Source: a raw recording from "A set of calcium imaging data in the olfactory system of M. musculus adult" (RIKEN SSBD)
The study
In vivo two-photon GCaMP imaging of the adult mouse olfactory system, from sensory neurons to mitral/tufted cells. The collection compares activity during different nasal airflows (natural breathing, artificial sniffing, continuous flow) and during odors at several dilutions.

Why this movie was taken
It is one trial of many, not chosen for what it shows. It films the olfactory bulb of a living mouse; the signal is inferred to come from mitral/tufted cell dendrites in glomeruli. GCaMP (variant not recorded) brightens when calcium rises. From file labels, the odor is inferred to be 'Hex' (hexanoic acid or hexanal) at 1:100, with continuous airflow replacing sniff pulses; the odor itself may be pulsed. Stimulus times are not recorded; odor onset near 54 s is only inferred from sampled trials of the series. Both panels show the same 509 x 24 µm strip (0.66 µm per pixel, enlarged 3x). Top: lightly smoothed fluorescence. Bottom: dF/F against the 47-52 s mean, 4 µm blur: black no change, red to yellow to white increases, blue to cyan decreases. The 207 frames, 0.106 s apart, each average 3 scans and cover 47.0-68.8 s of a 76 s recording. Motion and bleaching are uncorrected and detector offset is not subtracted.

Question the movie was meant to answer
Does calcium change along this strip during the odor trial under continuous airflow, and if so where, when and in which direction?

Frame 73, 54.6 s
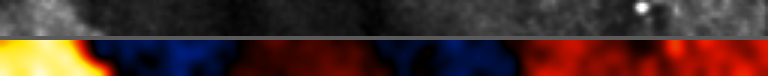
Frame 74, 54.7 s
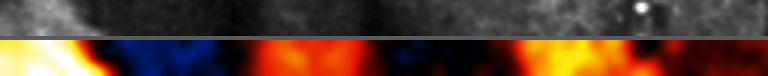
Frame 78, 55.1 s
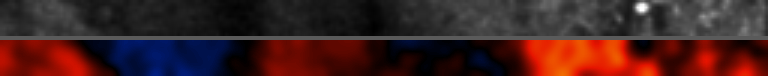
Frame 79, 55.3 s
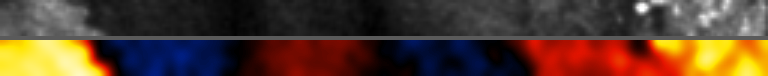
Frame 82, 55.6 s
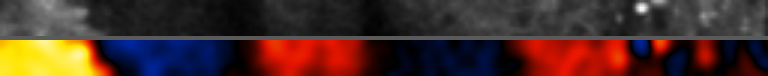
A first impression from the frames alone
Two neighbouring zones swap roles between the first and second odor cycles. Seen: in cycle 1 the near-soma stretch gives its largest response (still strong at 55.0 s), while tufts beyond the soma rise only weakly at 54.6 s and then fall into the deepest decrease seen in the contact-sheet frames (55.0 s). By 55.3 s this is reversed: beyond the soma calcium rises strongly and near the soma it is fading. In all later cycles beyond-soma bursts stay large, near-soma ones small, and beyond-soma troughs are shallower than at 55.0 s. Established: periglomerular and short-axon cells can mediate inhibition between glomeruli. Inference: the first near-soma burst may suppress its neighbour, whose response is released once the near-soma response adapts. Alternatively the beyond-soma receptor neurons have their own excitation-suppression sequence.

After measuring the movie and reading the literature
First odor pulse favours one zone, later pulses another
In one strip of mouse olfactory bulb, one zone responds most to the first odor pulse and then fades while the zone beside it starts weakly, dips, and responds strongly to later pulses in all three trials examined, but nothing measured shows that the first zone suppresses the second.

The tests that would decide cause (receptor-terminal imaging, silencing the first zone, trials where it does not respond) could not be run. What follows separates what is seen from what is inferred.

Seen: in 3 of 3 trials of one strip, odor pulses about 0.6 s apart drive two adjoining zones in opposite orders. The near-soma zone is largest on the first pulse and then fades; the beyond-soma zone is smallest on the first pulse and strong afterwards. Under continuous airflow beyond-soma goes from 0.22 to 0.67-0.81 while near-soma goes from 0.82 to 0.22 and below. The dip at 55.04 s, -0.21, is the lowest value in that movie, far below pre-odor minima (mean -0.035, SD 0.025). Under periodic airflow the order holds (0.33 to 0.56 and 0.32 to 0.54; near-soma 1.38 to 0.64 and 0.68), but both zones respond to pulse 2, so a clean swap is present in 1 of 3 trials. There the first trough is only modestly deeper than clean-air troughs. Motion, saturation and repeated frames do not explain it. Averaging three scans per frame and the 4 µm blur cannot create alternating bursts 0.6 s apart or a zone-wide dip, but they hide events faster than 0.1 s; the excerpt omits the first 47 s.

Does near-soma suppress its neighbour? The data do not show it. Beyond-soma reaches its weak peak when near-soma is at only 7-20% of its own. A larger near-soma burst under periodic flow goes with no weaker neighbour and no deeper trough, though airflow also differs. The first fall is no faster than later ones. The dip has no gradient from the border, and in 2 of 3 trials the zone falls lower after the odor, with near-soma nearly silent. Against my reading: the main-trial dip is twice as deep as its post-odor dip, and detrended peaks of the zones are negatively related (-0.30, -0.51, -0.71; one p<0.05). Raw correlations are strong too, but similar for the non-adjacent mid zone.

Inferred: separate adapting and facilitating patterns, source unknown. The nearest opened paper reports these types together, including a slow facilitating response to hexanoic acid, already in glutamate input to mitral/tufted cells (PMC8059884). Broad fast inhibition stays possible, since receptor block eliminated M/T suppression (PMC8578712); published inhibition between glomeruli is sparse and unorganised in space (PMC6367436).

The source paper was not found. What is left as new is one instance in one strip. The observation stands; the lateral-inhibition cause is not supported, nor ruled out.

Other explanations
(1) Near-soma specifically suppresses its neighbour, about 10%. For: adjacency; raw within-trial Spearman -0.55, -0.94, -0.90; detrended peaks -0.30, -0.51, -0.71 (one of three p<0.05); using near-soma rise instead, -0.20, -0.77 (p=0.01), -0.37. Against: which trial is significant depends on the near-soma measure; the non-adjacent mid zone has raw -0.95, -0.77, -0.93; trough depth is unrelated (+0.34, +0.13, +0.08, none significant); timing, amplitude, decay and spatial tests do not show it. Published inhibition is sparse and not organised by adjacency (PMC6367436).

(2) Broad or feed-forward inhibition recruited by the first pulse from many glomeruli, then adapting, about 20%. For: deep first trough in main; the left zone is also weaker in cycle 1 (1.30 vs 1.47; 1.09 vs 1.44; 1.16 vs 1.49); glutamate-receptor block eliminated M/T suppressive responses (PMC8578712). Against: not separable from input dynamics here; near-soma and mid are not held down in cycle 1.

(3) A weaker or differently timed first odor pulse as the whole cause, about 5%. Against: at matched left-zone level in main (1.06 and 1.01) beyond-soma is 0.22 and 0.69, and near-soma is largest in cycle 1.

(4) Motion, saturation, duplicates or display scaling, <3%. Focus drift is argued against only by the stable soma.

(5) A weak burst decaying to the ordinary sniff trough: accounts for much of the dip under periodic flow but not in main, where pre-odor minima are only -0.035 on average.

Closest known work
PMC8059884 (Moran et al. 2021; opened, passages read): nearest. Same: glomeruli in one field show adapting, facilitating or suppressive responses over successive inhalations, hexanoic acid gives a slow facilitating example, and M/T calcium follows glutamate input (r=0.87-0.90 for the change index). Left as new: only this instance, a first-cycle below-rest dip in one zone beside an adapting one, in 3 trials of one strip.

PMC8578712 (opened, passages read): blocking multisynaptic activity reduces adaptation of glutamate input and eliminates M/T suppressive responses, which keeps a circuit cause open and is in tension with a purely input account.

PMC6367436 (opened, passages read): about 5% of stimulated spots inhibit a given M/T neuron, from unorganised positions.

PMC6597857 (opened, passages read): inhalation-linked phasic suppression of M/T cells by odor and by clean air.

PMC3610170 (opened, passages read): sniff-locked M/T glomerular calcium with habituation; no paired exchange.

PMC6397952 (abstract only): M/T responses to concentration change across sniffs.

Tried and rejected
Not runnable: receptor-terminal input, local silencing or drugs, trials without a near-soma response, other dilutions.

Run, without support for neighbour suppression: first-burst amplitude across trials, spatial gradient of the dip, order of peaks, speed of the first fall, trough correlation. Run, partly for it: detrended peak correlation, negative in 3 of 3, p<0.05 in 1 of 3.

Corrected: my near-soma window in checks let the tail of burst 1 into cycle 2 (0.37, 0.68, 0.75 instead of 0.22, 0.64, 0.68). With the clean window the detrended peak correlations became -0.30, -0.51, -0.71 (from -0.39, -0.57, -0.74), and the trough correlation fell from +0.63, +0.18, +0.16 to +0.34, +0.13, +0.08; I dropped the 'wrong sign' argument. Near-soma versus the next beyond-soma peak gives +0.69, +0.32, -0.12, no consistent pattern.

Raw within-trial rank correlations are not used as evidence, since any adapting zone gives them. Gray-panel dF/F was not used as a scale, because it exaggerates amplitudes about 1.5-3.6 fold.

